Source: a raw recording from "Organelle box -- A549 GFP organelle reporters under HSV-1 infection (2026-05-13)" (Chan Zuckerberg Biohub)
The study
Live human lung adenocarcinoma cells (A549), each well carrying one GFP-tagged organelle marker, are filmed uninfected or with mCherry-tagged herpes simplex virus 1 (HSV-1), to build a collection of organelle recordings under infection.

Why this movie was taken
It is one of 15 fields of infected well B4 (MOI 3) with this marker; 9 fields of uninfected well A4 are the control. Nobody chose it for what it shows, and it may be uneventful. Four panels of one field: top left, GFP-tagged VPS35 (retromer / endosomes), maximum projection that may not span the cells' whole depth; top right, label-free phase reconstructed from brightfield, one plane; bottom left, viral mCherry, the signal that marks infected cells, one plane; bottom right, Hoechst (DNA), one plane. Spinning-disk confocal, 0.352 µm per pixel. Only 8 frames, at 0, 3, 6, 9, 12, 15, 18 and 21 h after virus was added; cells can move, divide or detach unseen between frames. Fluorescence is reduced in size and shown at fixed contrast with gamma 0.7; the brightest parts can saturate. Bleaching, drift and focus are not corrected. Fields of one well may overlap and are not independent replicates.

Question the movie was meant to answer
Do the VPS35 signal, cell shape, viral mCherry and Hoechst-stained nuclei change over 21 h after virus is added, and if so when and in which cells?

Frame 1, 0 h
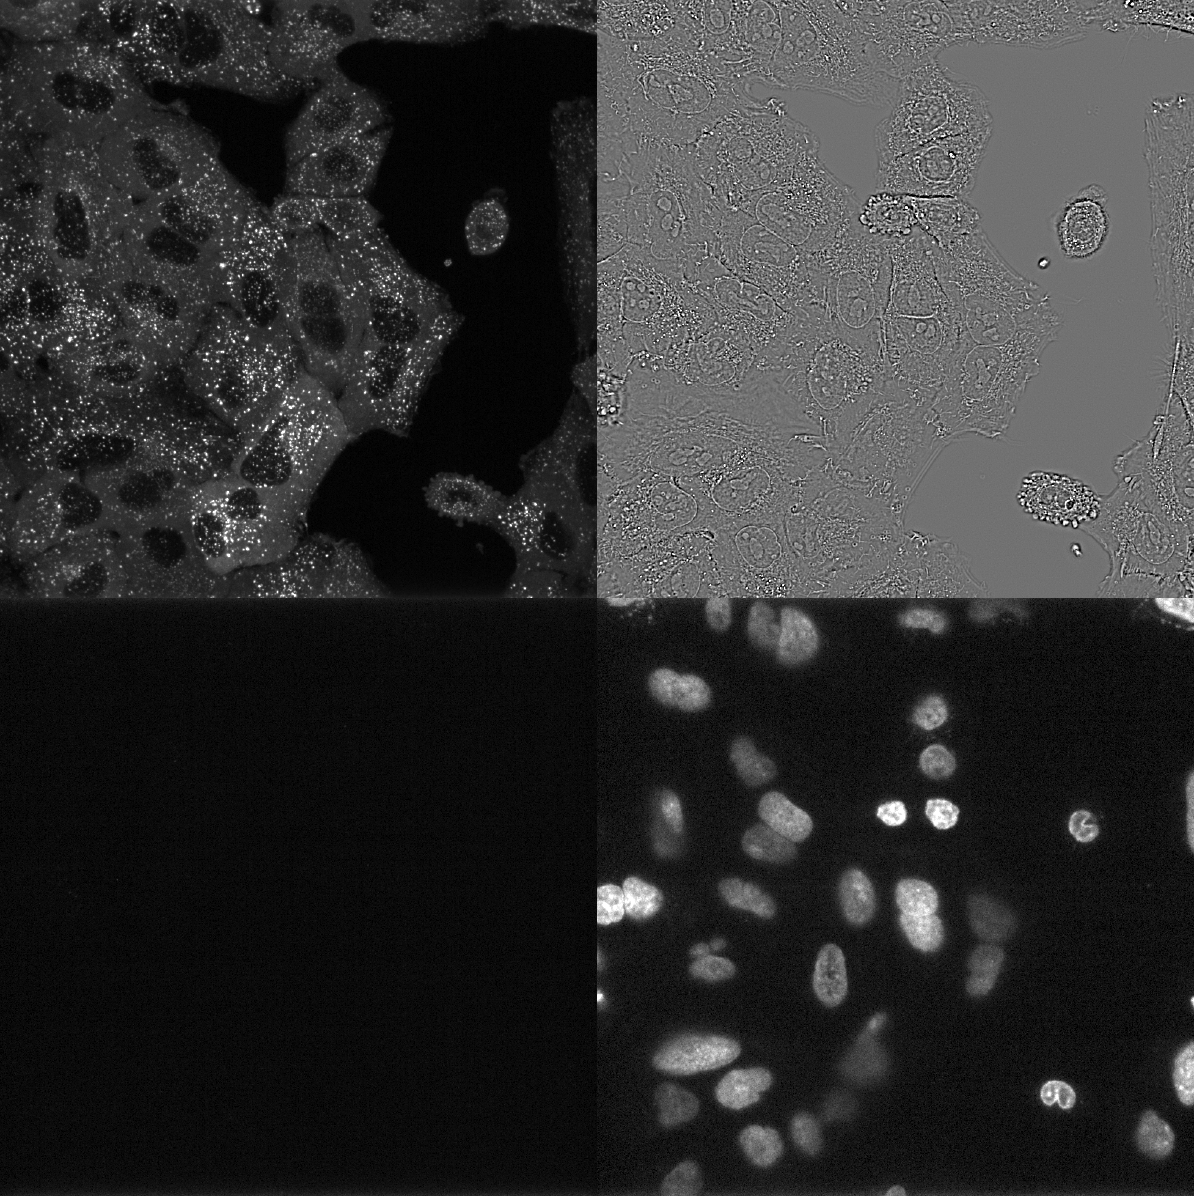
These A549 cells form a flat epithelial island with a free edge, and each depends on retromer to sort endosomal cargo. VPS35 is the scaffold of retromer's core trimer, which cycles between the cytosol and endosome membranes and helps return receptors to the Golgi or plasma membrane. That cycling fits the frame: GFP-VPS35 marks many discrete puncta, probably endosomes, over a dim cytosolic pool, and is largely excluded from nuclei. Puncta cluster beside the nucleus in some cells and scatter in others, so the cells already differ before infection can act.

HSV-1 delivers its DNA to the nucleus, where it is transcribed and replicated; in other work, late infection remodels chromatin, rounds cells and redirects membrane traffic for envelope assembly. The experiment asks whether retromer's distribution changes along the way.

At 0 h no cell shows viral mCherry above background, as expected before viral gene expression; virus may still be bound or entering. Most cells are spread, with visible nucleoli and oval or lobed nuclei. A few are rounded and granular with small, bright or indented nuclei, and one nucleus has small satellite bodies. These are probably stressed or dying cells, or abnormal divisions, and too early to blame on the virus.

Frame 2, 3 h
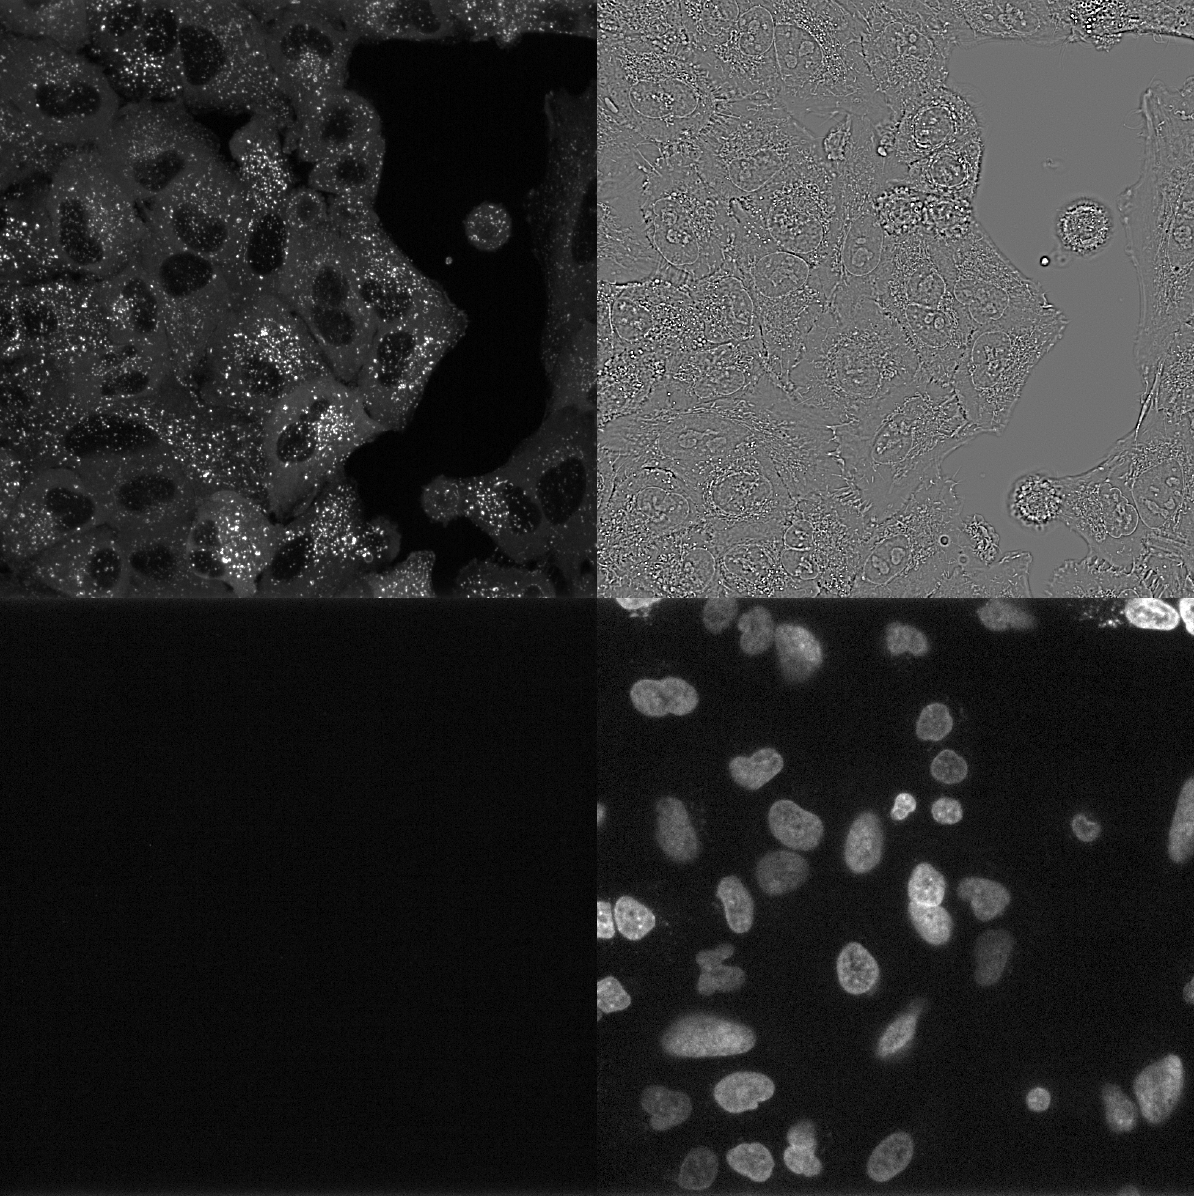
The cells are still behaving like a motile epithelium, with no detectable viral takeover. Viral mCherry remains at background in every cell, which fits an early stage: in other work HSV-1 genomes reach the nucleus and begin transcription within hours, but a fluorescent reporter needs time to accumulate and mature. Its absence doesn't show that cells are uninfected.

Cells at the free edge have moved and spread, nearly closing the upper cleft and advancing into the lower gap, so adhesion and actin-driven motility probably still work. Retromer also still loads onto membranes: VPS35 stays in discrete puncta, with clusters beside some nuclei. These vary cell by cell and show no shared shift.

The isolated granular cells have become rounder, and their nuclei remain small, which supports stress or death already under way before infection. Many spread-cell nuclei look sharper, probably a focus change rather than chromatin remodelling. The apparent satellite bodies now look joined to their nucleus, so a lobed nucleus is likelier than separate fragments.

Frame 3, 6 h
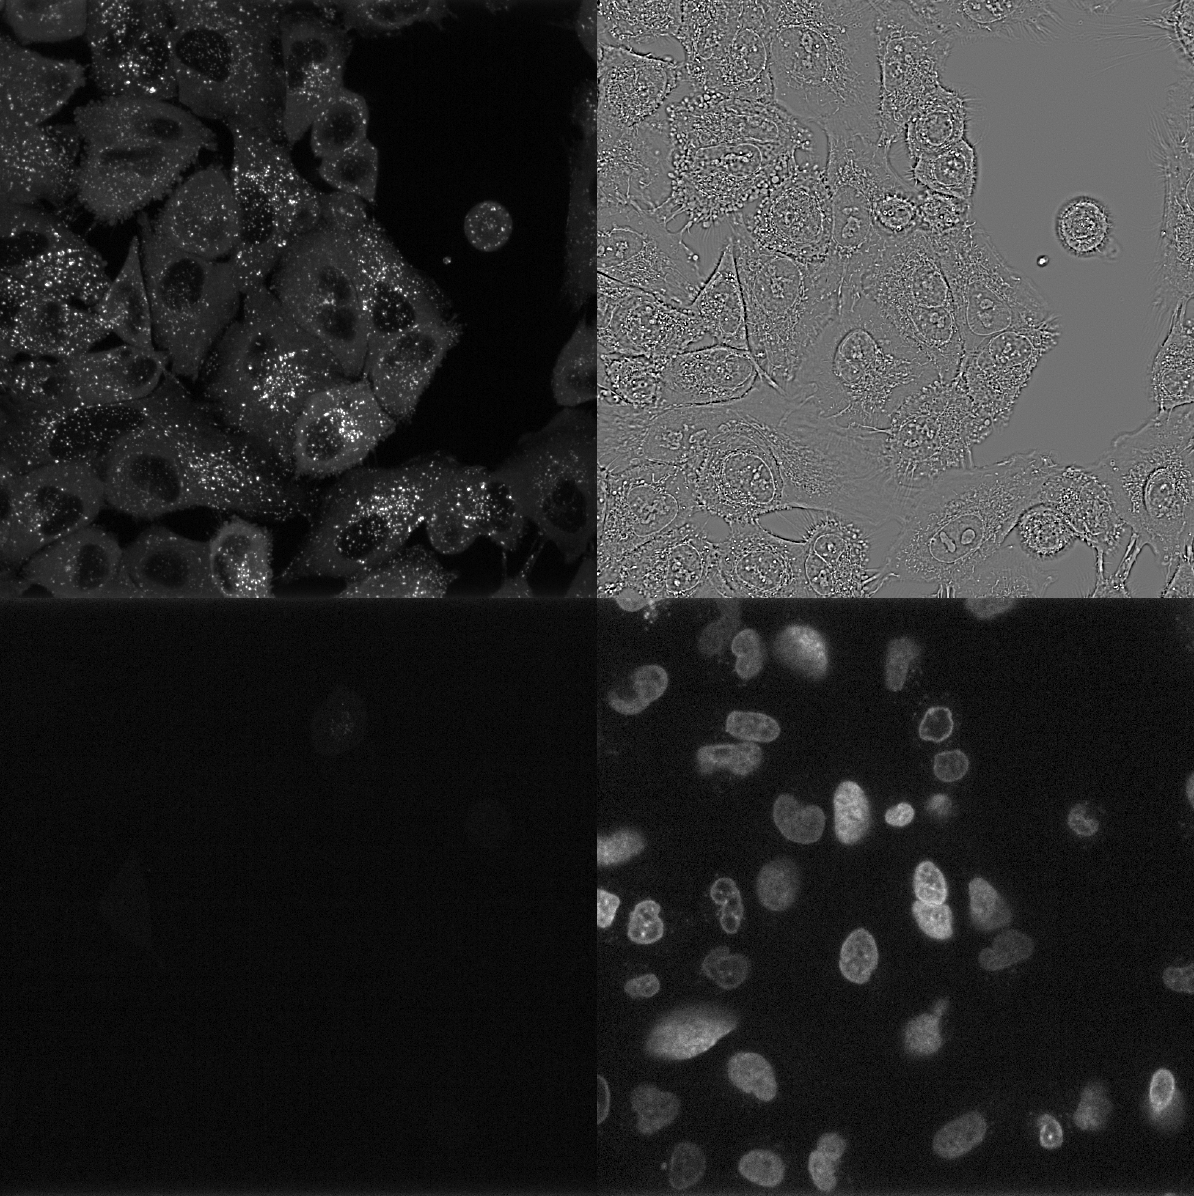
The first cells are entering the productive phase of HSV-1 infection. Viral mCherry rises to a few times background in a cell at the island's free edge, with fine granules already over its nucleus, and more faintly in a shrunken triangular cell and the isolated round cell. The round cell had no such signal at 0 or 3 h, so autofluorescence is unlikely. The edge cell's nucleus was evenly filled at 3 h, but its DNA now forms a thin rim around a dark interior. The triangular cell's lobed nucleus is similarly hollow. Expanding viral replication compartments probably push host chromatin against the envelope, as in other cells [PMC6832731]; nearby nuclei stay filled, so focus alone is unlikely to explain the rims.

Cell-cell contacts are loosening: several cells on the left have retracted, opening gaps and leaving spiky margins, while others still spread across the lower gap. Uninfected sheets keep spreading over these hours, so ordinary motility is a poor explanation, although most retracting cells lack detectable mCherry; infection may act before the reporter shows. VPS35 remains punctate, though some contracted cells show fewer puncta over a brighter cytosol, perhaps because they are thicker. Retromer is not clearly redistributed yet.

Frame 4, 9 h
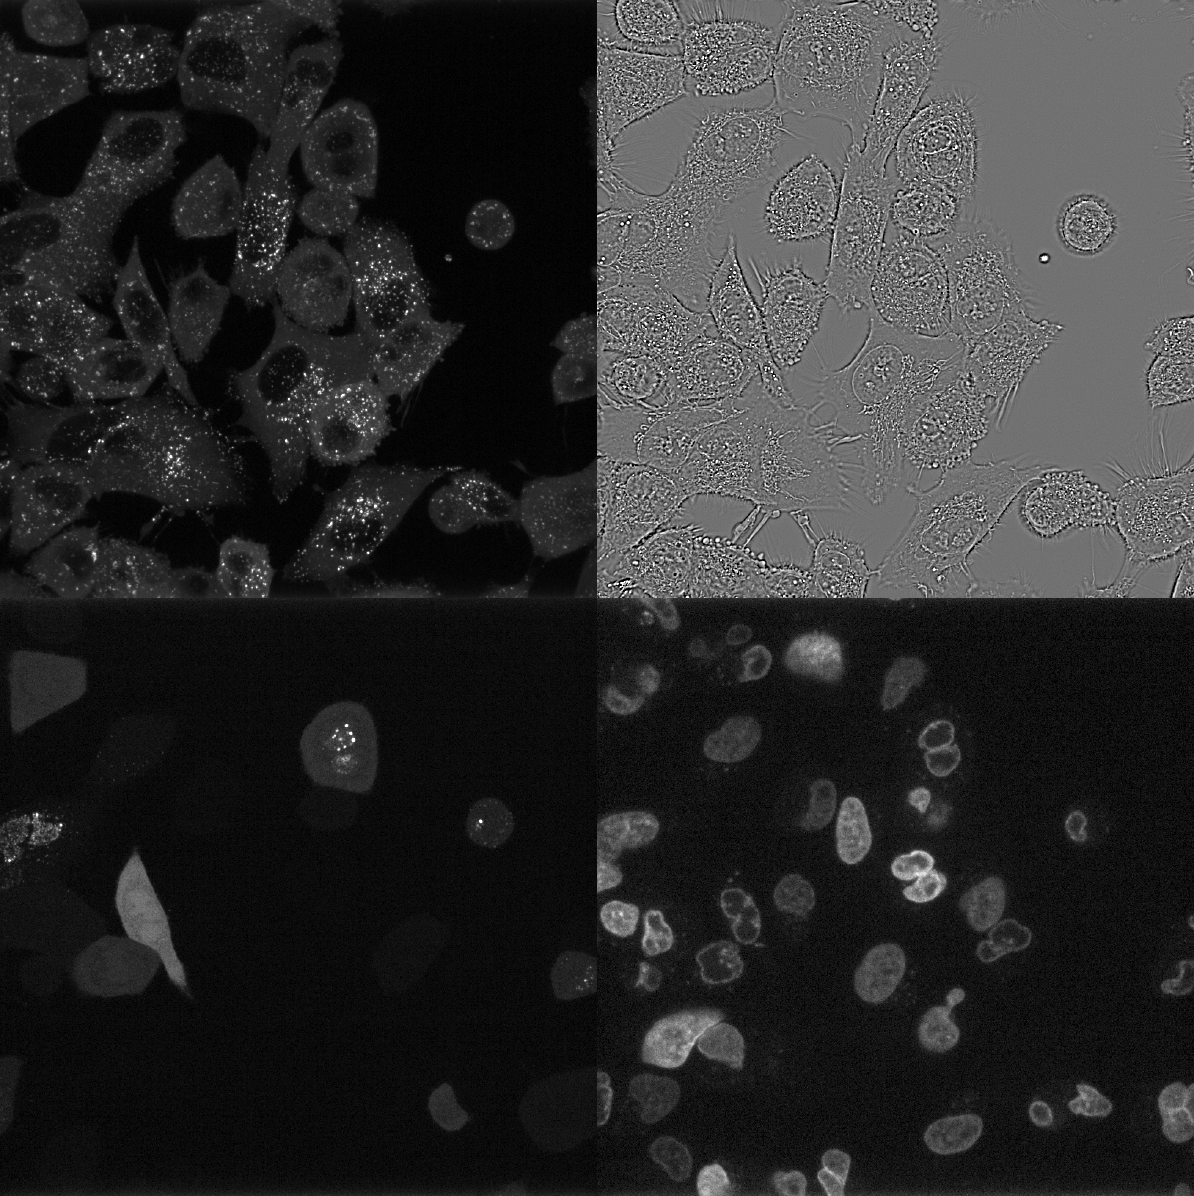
Viral gene expression is now clear in a minority of cells and faint in others, so infection is asynchronous. The formerly triangular cell fills brightly with mCherry, and the isolated round cell rises too. Others glow diffusely, but the edge cell's nuclear granules grow brighter, and a cell at the left margin concentrates mCherry in granules over its nucleus, perhaps viral assemblies or aggregates.

More nuclei have rimmed DNA, including the central paired nuclei, whose cell rounds up with no detectable mCherry. Chromatin displacement can therefore precede detectable reporter.

Two cells have probably fused. At 6 h the edge cell's mCherry stopped at the border with the cell below, which had none and whose nucleus was still mostly filled. Now one outline encloses both nuclei, both hollow and granule-bearing, in evenly filled cytoplasm. Glycoprotein-driven fusion would do this; independent late expression with overlap is less likely.

The sheet loses cohesion as central cells contract, leaving wide gaps and retraction fibres, whereas uninfected sheets keep closing theirs. VPS35 puncta are sparse over diffuse cytosol in the edge cell and several contracted cells, while spread cells keep bright puncta. Puncta have thinned overall but not in uninfected fields, so retromer may be leaving endosomes, though rounding could also dilute their contrast.

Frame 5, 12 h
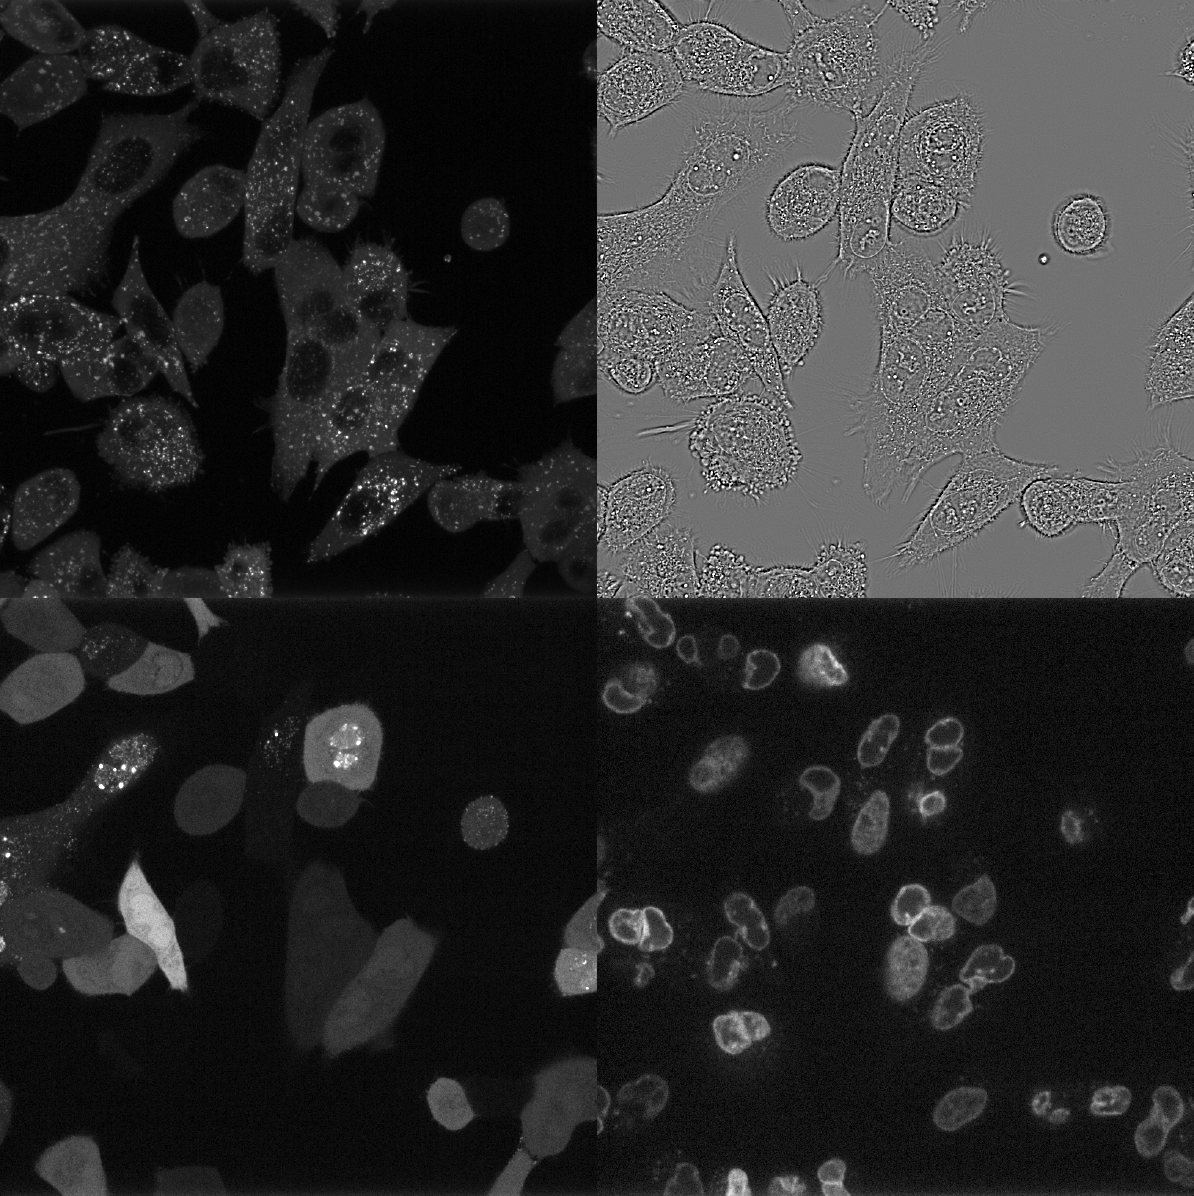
Infection now reaches most cells. mCherry rises strongly in the upper-left group, while the edge cell's granules coarsen over both hollow nuclei. In the spread left cell, granules now crowd a nucleus that held almost none at 9 h and whose DNA excludes rounded pockets, probably viral replication compartments.

Cell fusion now looks likelier. The central rounded cell's boundary has vanished into its spread neighbour, and one dim mCherry outline covers two rimmed nuclei beside a still-filled one. Next to it, a faintly positive edge cell and an mCherry-negative, GFP-bright cell at 9 h are now one evenly filled body with two rimmed nuclei. The elongated cell above likewise appears to enclose a rimmed, granule-bearing nucleus and a filled one. Viral glycoproteins could be joining cells at different infection stages, although overlap remains possible.

The large lower-left spread area, which held two big nuclei at 9 h and is probably at least two cells, has collapsed into a blebbed mound. Its two central nuclei are newly rimmed, yet mCherry is only a trace above background. Its VPS35 puncta remain abundant, so rounding alone need not erase them. The edge cell has about half the puncta density of the mCherry-negative lower spread cell, which keeps bright clusters; yet the brightest mCherry cell also retains puncta, so retromer loss isn't uniform.

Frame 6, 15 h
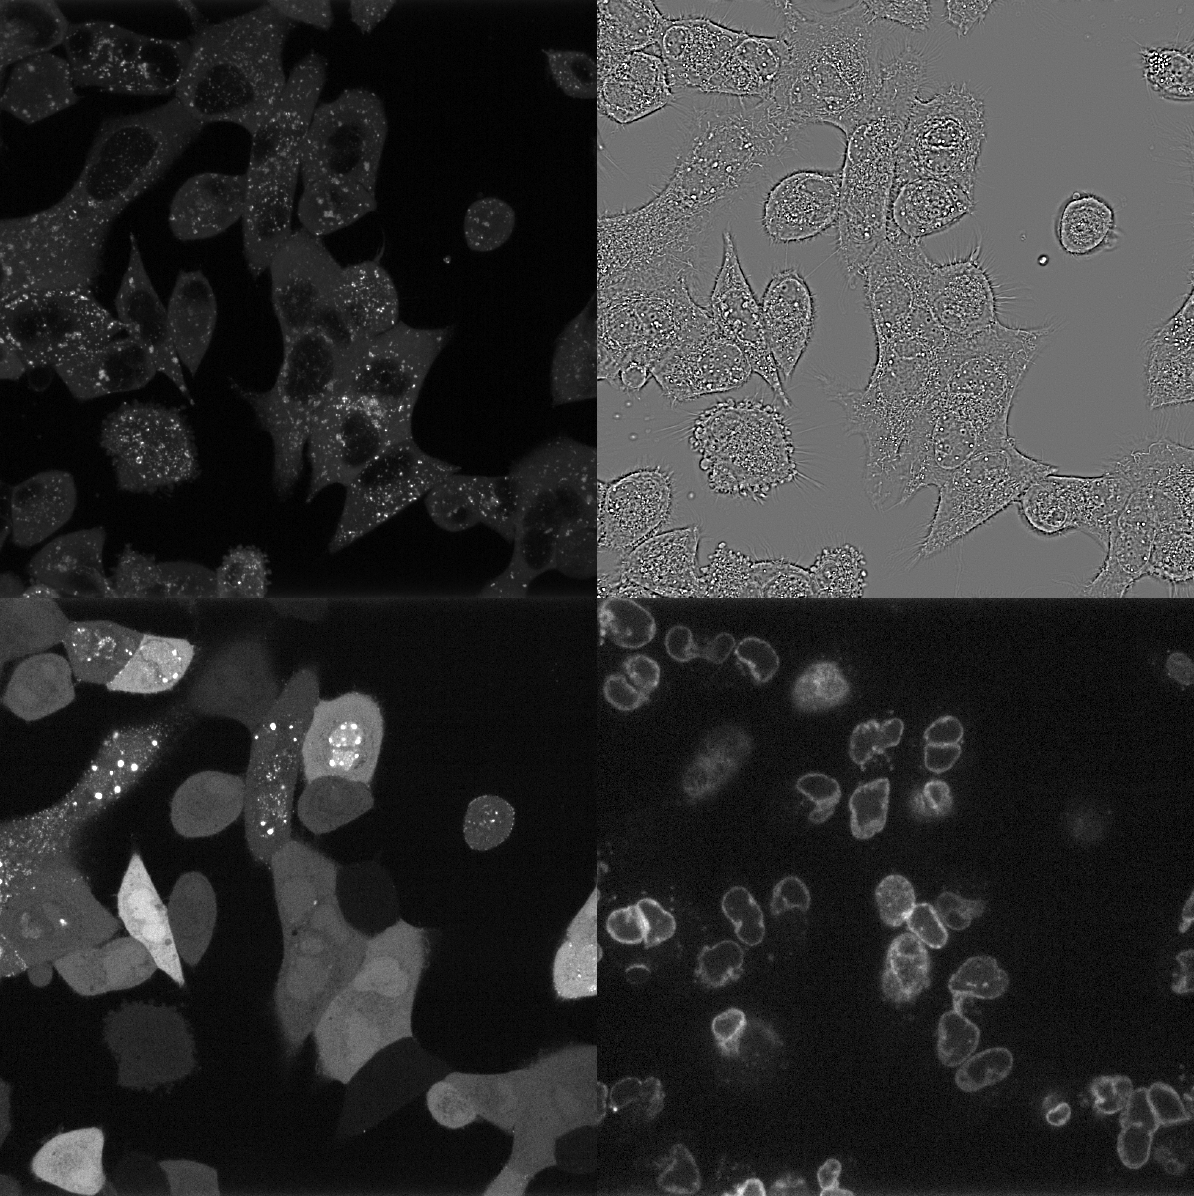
Infection is now advancing through the last late starters. The blebbed lower-left mound, which had rimmed DNA but only a trace of mCherry at 12 h, now glows dimly and evenly, so strong reporter expression followed the nuclear change. The lower spread cell also turns faintly positive as its filled nucleus becomes rimmed, and the rounded cell beside the multinucleate one is equally faint.

Fusion gains support in the elongated cell: diffuse mCherry and granules now extend along it, and its formerly filled lower nucleus is rimmed. In the central multinucleate cell, mCherry rises throughout and the large filled nucleus develops pockets, as expected if nuclei share viral proteins. Sharp mCherry steps against two neighbours, one about 1.6-fold brighter and one much dimmer, argue that those cells remain separate, even where their borders look faint in phase.

In the left spread cell, the bright granules enlarge, probably by merging or growth, while many fine ones remain. VPS35 clusters in the lower spread cell give way to scattered, fainter puncta at similar density, whereas in the brighter central neighbour bright clusters gather between its two nuclei. Retromer is therefore rearranging cell by cell rather than disappearing uniformly.

